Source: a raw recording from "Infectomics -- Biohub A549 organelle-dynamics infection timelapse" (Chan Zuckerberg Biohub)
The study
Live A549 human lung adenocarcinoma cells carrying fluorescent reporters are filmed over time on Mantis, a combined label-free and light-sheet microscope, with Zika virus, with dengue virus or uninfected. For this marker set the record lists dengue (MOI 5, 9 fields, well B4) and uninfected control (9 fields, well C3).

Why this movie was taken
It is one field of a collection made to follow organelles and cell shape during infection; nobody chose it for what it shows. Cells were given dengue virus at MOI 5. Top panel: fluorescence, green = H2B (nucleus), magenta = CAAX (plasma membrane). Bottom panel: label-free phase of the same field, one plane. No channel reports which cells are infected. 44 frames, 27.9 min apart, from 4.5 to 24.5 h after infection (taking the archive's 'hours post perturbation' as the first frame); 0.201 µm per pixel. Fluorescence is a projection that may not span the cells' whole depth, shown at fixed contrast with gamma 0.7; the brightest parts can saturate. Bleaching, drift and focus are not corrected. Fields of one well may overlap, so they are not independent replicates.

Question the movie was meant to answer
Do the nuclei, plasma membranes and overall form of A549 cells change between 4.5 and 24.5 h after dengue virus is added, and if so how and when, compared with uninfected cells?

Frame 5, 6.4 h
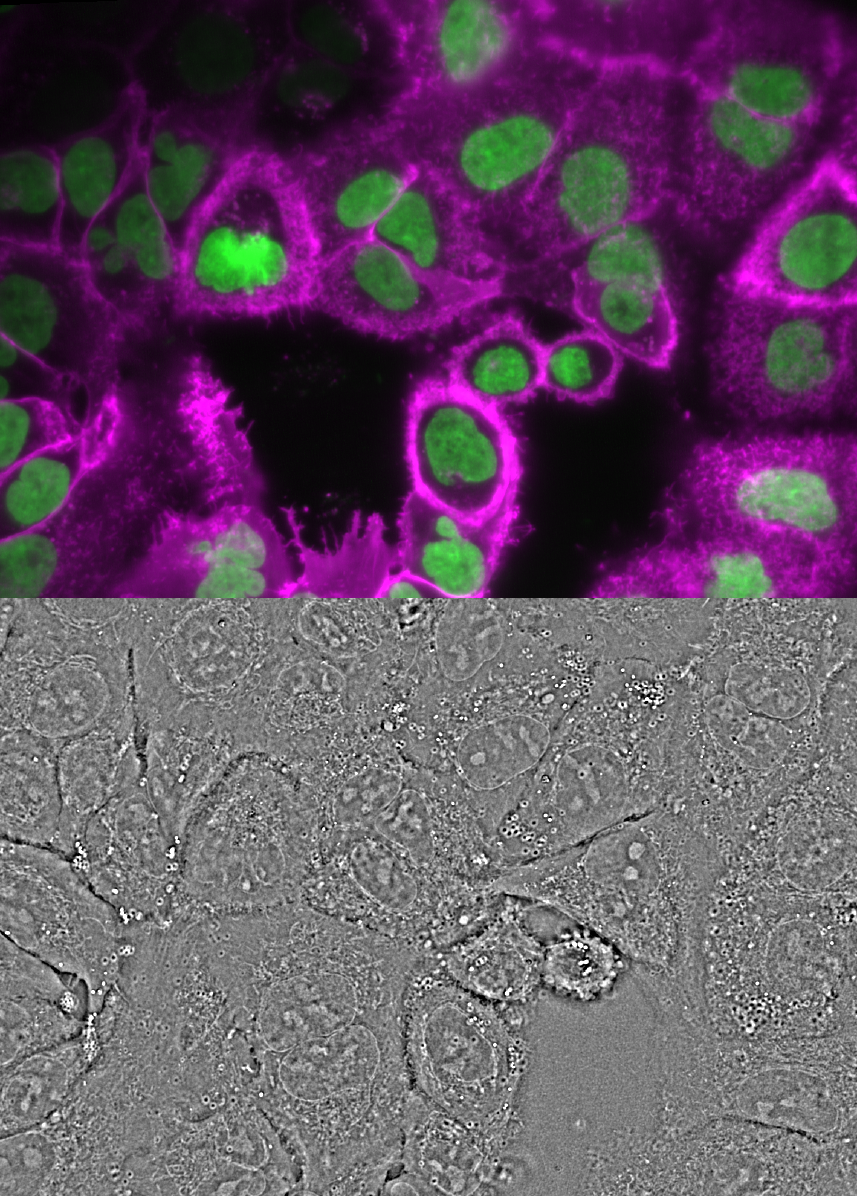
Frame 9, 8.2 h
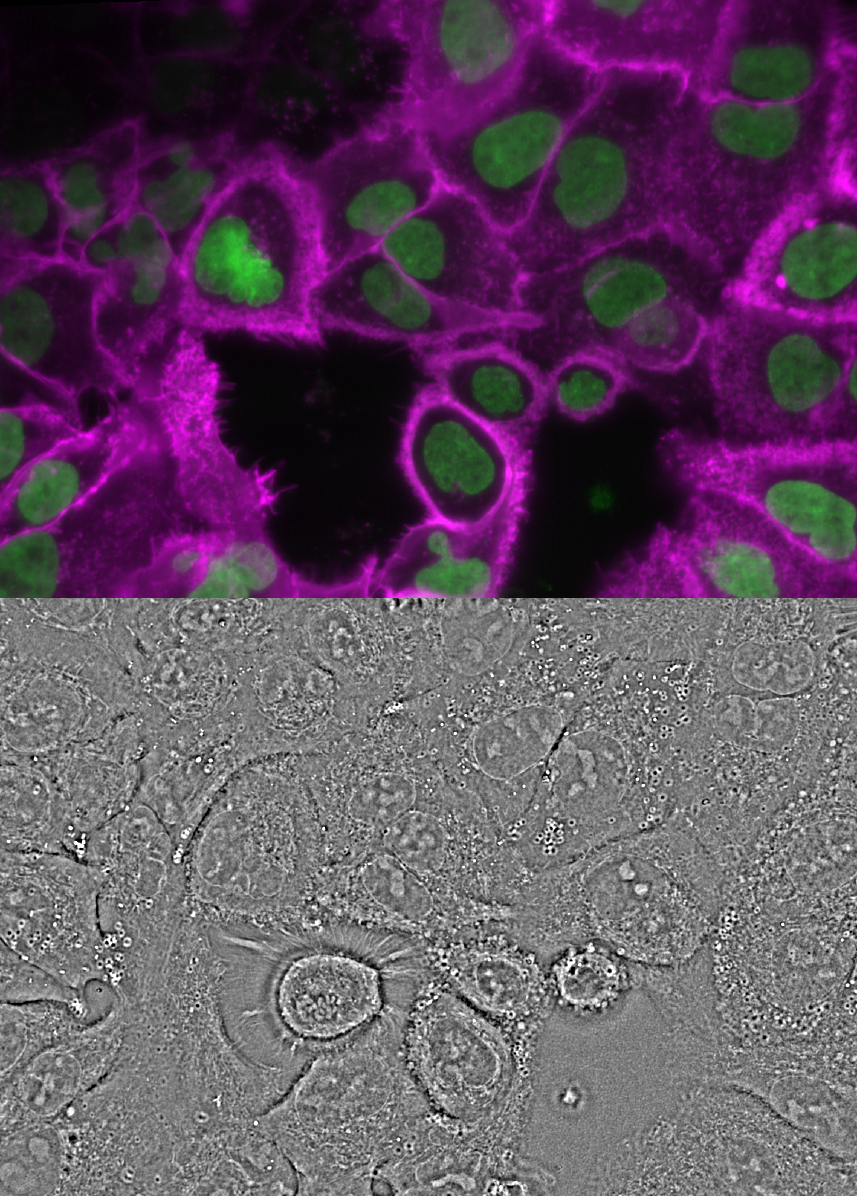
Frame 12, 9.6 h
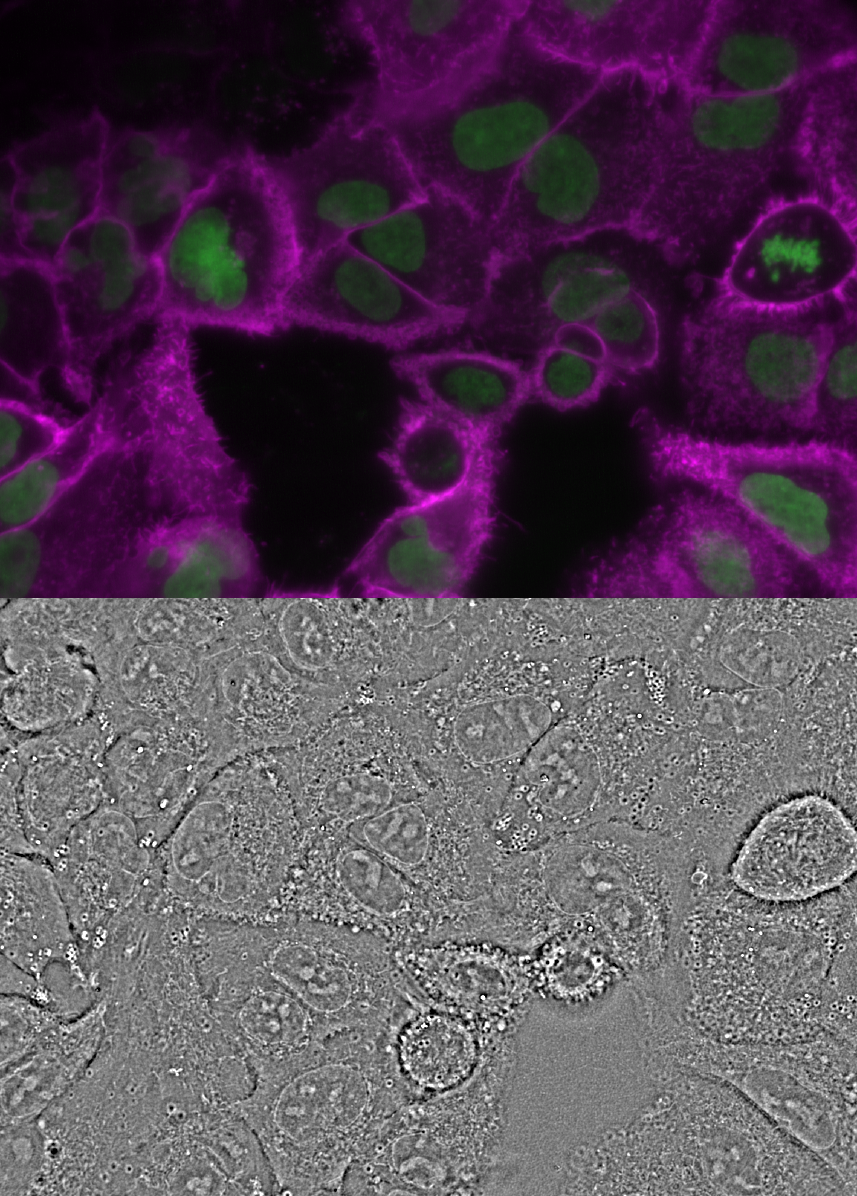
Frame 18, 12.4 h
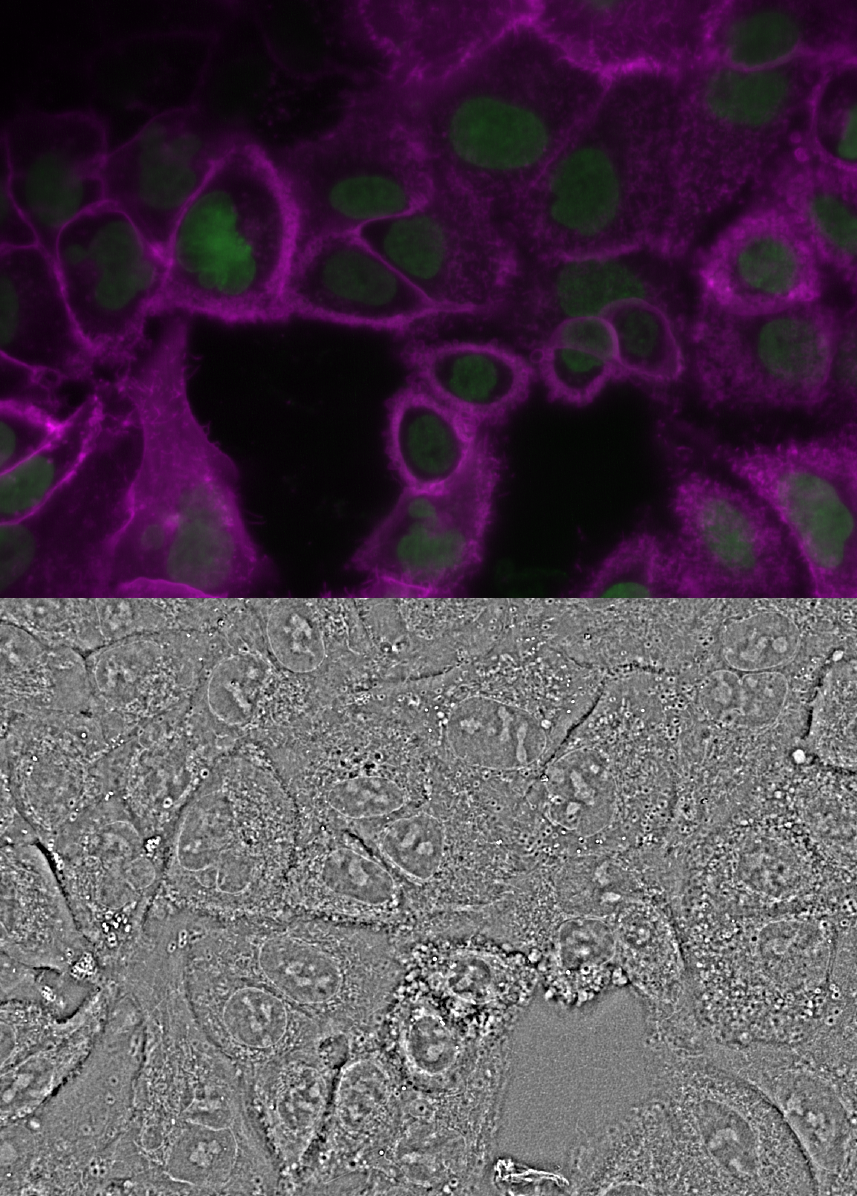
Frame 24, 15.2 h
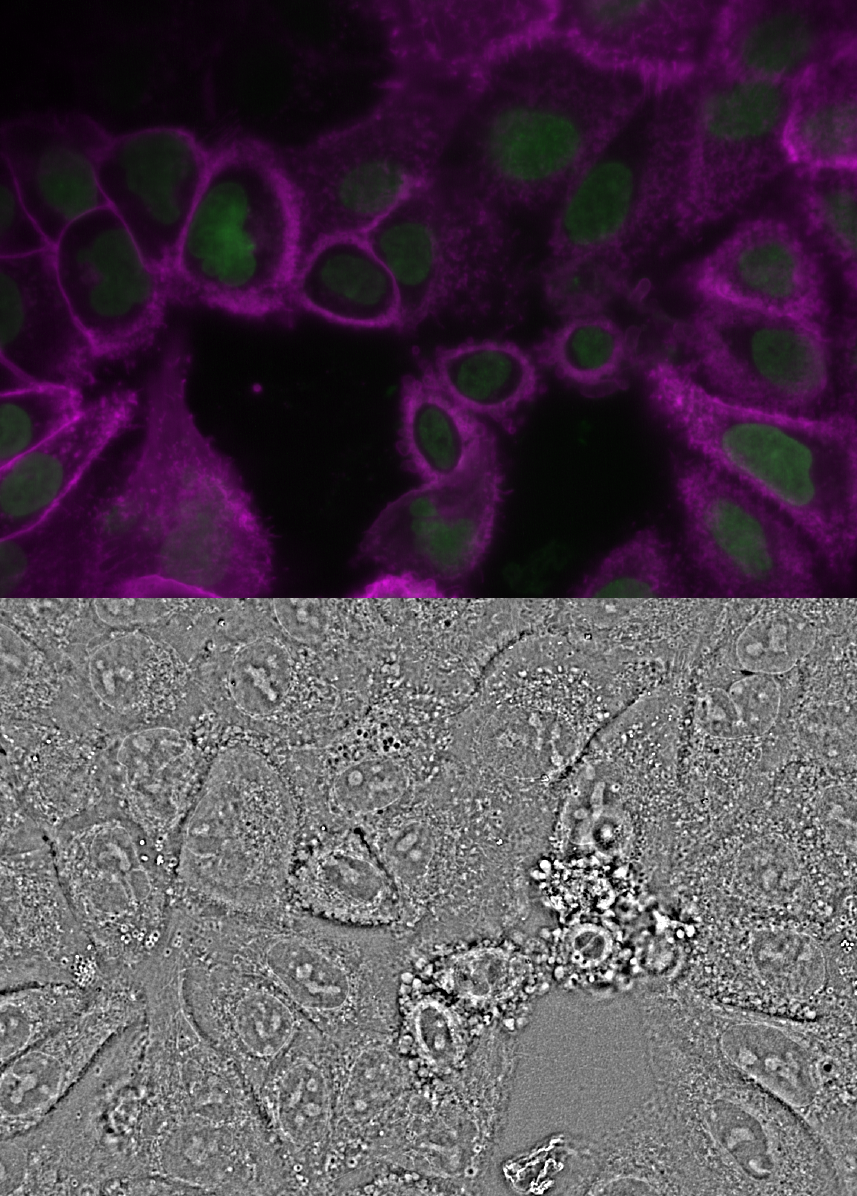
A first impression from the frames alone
Freshly divided small cell pushes a lobe, and briefly its whole nucleus, into or under a neighbour, then withdraws as that neighbour dies: an aborted cell-in-cell event?. Seen: by 9.6 h a smooth, round, H2B-free CAAX ring adjoins the small daughter and overlaps the neighbours. The nucleus passes through the waist at 10.1 h. At 11.0-11.5 h it lies in the ring and the original compartment looks empty. It straddles both at 12.4-12.9 h and is back by 13.3 h. The overlapped neighbour is a blebbing mass by 13.8 h, and the smaller neighbour's separate outline is also gone. Established: rounded, poorly adherent post-mitotic epithelial cells can invade neighbours (entosis), and nuclei can squeeze through constrictions. Inference: the smooth ring, the overlap and a nucleus travelling both ways resemble a reversible, incomplete invasion. The host's collapse within one or two frames of withdrawal suggests a link, such as host damage, or a host already dying and letting go. A single-plane phase image and a projection cannot separate inside from underneath. This is also the first death in the field, so its cause may not be dengue.

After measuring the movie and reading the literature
Daughter cell's nucleus shuttles into neighbour's footprint and back
In one cell of one movie, a recently divided small cell pushed a smooth lobe into the area covered by its neighbour, squeezed its nucleus through a 2-3 micrometre neck into that lobe and brought it back about three hours later, just before the neighbour died; whether the lobe was inside, under or over the neighbour, and whether the two events are linked, could not be tested.

Seen, in one cell of one movie: a small daughter of the 6.4 h division stays rounded and blebbing beside a gap. From 8.7 h it grows a smooth CAAX-ringed lobe into the footprint of the neighbour above. At 10.1 h its nucleus is an hourglass about 3.4 µm wide at the waist. The H2B share in the lobe is 0.41 at frame 13, 0.88 at frame 16, 0.57-0.63 at frames 18-19 and 0.02 at frame 20. The nucleus is unbroken across the neck in frames 13-15, which identifies it as the daughter's; total H2B relative to the sister was too unsteady to add to this.

Untested: where the lobe lies in height. The projection could by itself make a lobe above or below a neighbour look like one inside it, and could make an overlying cell edge look like a septum. It could not make the nucleus an hourglass and then carry it through in successive frames. The stack was not available.

My preferred reading, at about 50%, is that the daughter wedged under or over its neighbour's free edge and that this edge made the neck. The septum seems to continue into the neighbour's margin in 4 of 8 frames, by eye; the automatic trace did not confirm it. The nucleus in the lobe is broad and in the phase plane of neighbouring nuclei, and the summed area grows from 131 to 206 µm². CAAX inside the lobe is brighter than in the body in 4 of 9 frames, darker in 3 and near equal in 2, so enclosure is neither shown nor excluded.

The full round trip recurred in 0 of 5 other movies, most sampled at every third frame. A one-way partial analogue occurred in 1 of 5, in a dengue field, and its neighbour lived. Overlapping cells with CAAX arcs occur in a control. No dengue effect can be claimed.

The neighbour rounds at 13.3 h and blebs at 13.8 h. Dying cells first appear by about 14.3 h in 2 of 3 other dengue fields, so coincidence is plausible; but those fields share a well, and the timing in the contacted cell is close. The phase-texture proxy rises in controls too and before the death here, so it does not support either view.

In print, the nearest paper opened is reversible entrapment seen with H2B and CAAX reporters (PMC8885815), with mitosis-driven entosis (PMC5505699) and release of entotic cells (PMC9102690). What is left as new is a single event with only lobe and nucleus going in and out, in a search limited to openly licensed papers. The record has no results.

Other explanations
1) True partial entosis or transient entrapment, the lobe enclosed by host membrane, then withdrawn: about 28%. For: round smooth lobe, bright contact, large neighbour nucleus pressed against it, brighter lobe interior in 4 of 9 frames. Against: the body never enters, no second ring resolved, darker interior in 3 of 9. 2) Autonomous stable bleb or cortical constriction, nucleus passing its neck: about 15%. For: smooth organelle-poor lobe on a blebbing body. Against: the lobe forms at the contact and the septum lies near the neighbour's edge. 3) Another cell's nucleus or projection artefact: under 5%; unbroken nucleus in 3 frames. Separate question, neighbour death (cause untested). a) Unrelated death in this well: about 55%. For: 2 of 3 other dengue fields first show dying cells by frame 22 (B4_000002, B4_002001; checks, sampled every third frame). Against: in this field it is the first death and it follows the return of the nucleus by 1 frame, in the very cell that was contacted; one coincidence cannot be assessed. b) Host already contracting, expelling the lobe: about 30%; sequence limited by 28-min sampling. c) Intrusion harmed the host: about 15%; in the analogue (n = 1) the neighbour survived.

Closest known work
Nearest, opened: PMC8885815, reversible 'transient cell entrapment' of MDA-MB-231 cells (H2B-mCherry/CAAX-mCherry) in RPE1, ROCK-dependent, resolving within hours. Same: entry and exit over hours, boundaries kept. Differs: heterotypic, donor cells described as trapped inside; no nucleus shuttling in the passages read. PMC5505699 (opened): mitosis-driven entosis; partial structures in taxol-treated MCF7; no nuclear return in passages read. PMC5624876 (opened): entosis stages in adherent A431 and MCF7, mentions release. PMC9102690 (opened): review, 12-18% of internalised cells released. Not opened, abstracts only: PMC4522647 and PMC8253594 (leader blebs and necks), PMC3777879 (T-cell nucleus through endothelium). The dengue plus cell-in-cell search found none. Left as new: one A549 event in which only a lobe and nucleus go in and come back while the body stays out.

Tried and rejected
Otsu segmentation merged touching nuclei. Gradient watershed gave a drifting daughter/sister ratio and failed at frames 18-21. The septum ridge trace wandered. CAAX grey level in the lobe was mixed and decides nothing. The phase-texture proxy is not a death count: in the main movie it rises at frame 15 (12.0), before any death seen, in B4_001002 from about frame 14, and it also rises late in both controls (15.2 and 21.9 at frame 44, above B4_002001's 15.4 in one of them); I therefore no longer use it as evidence for a death onset.

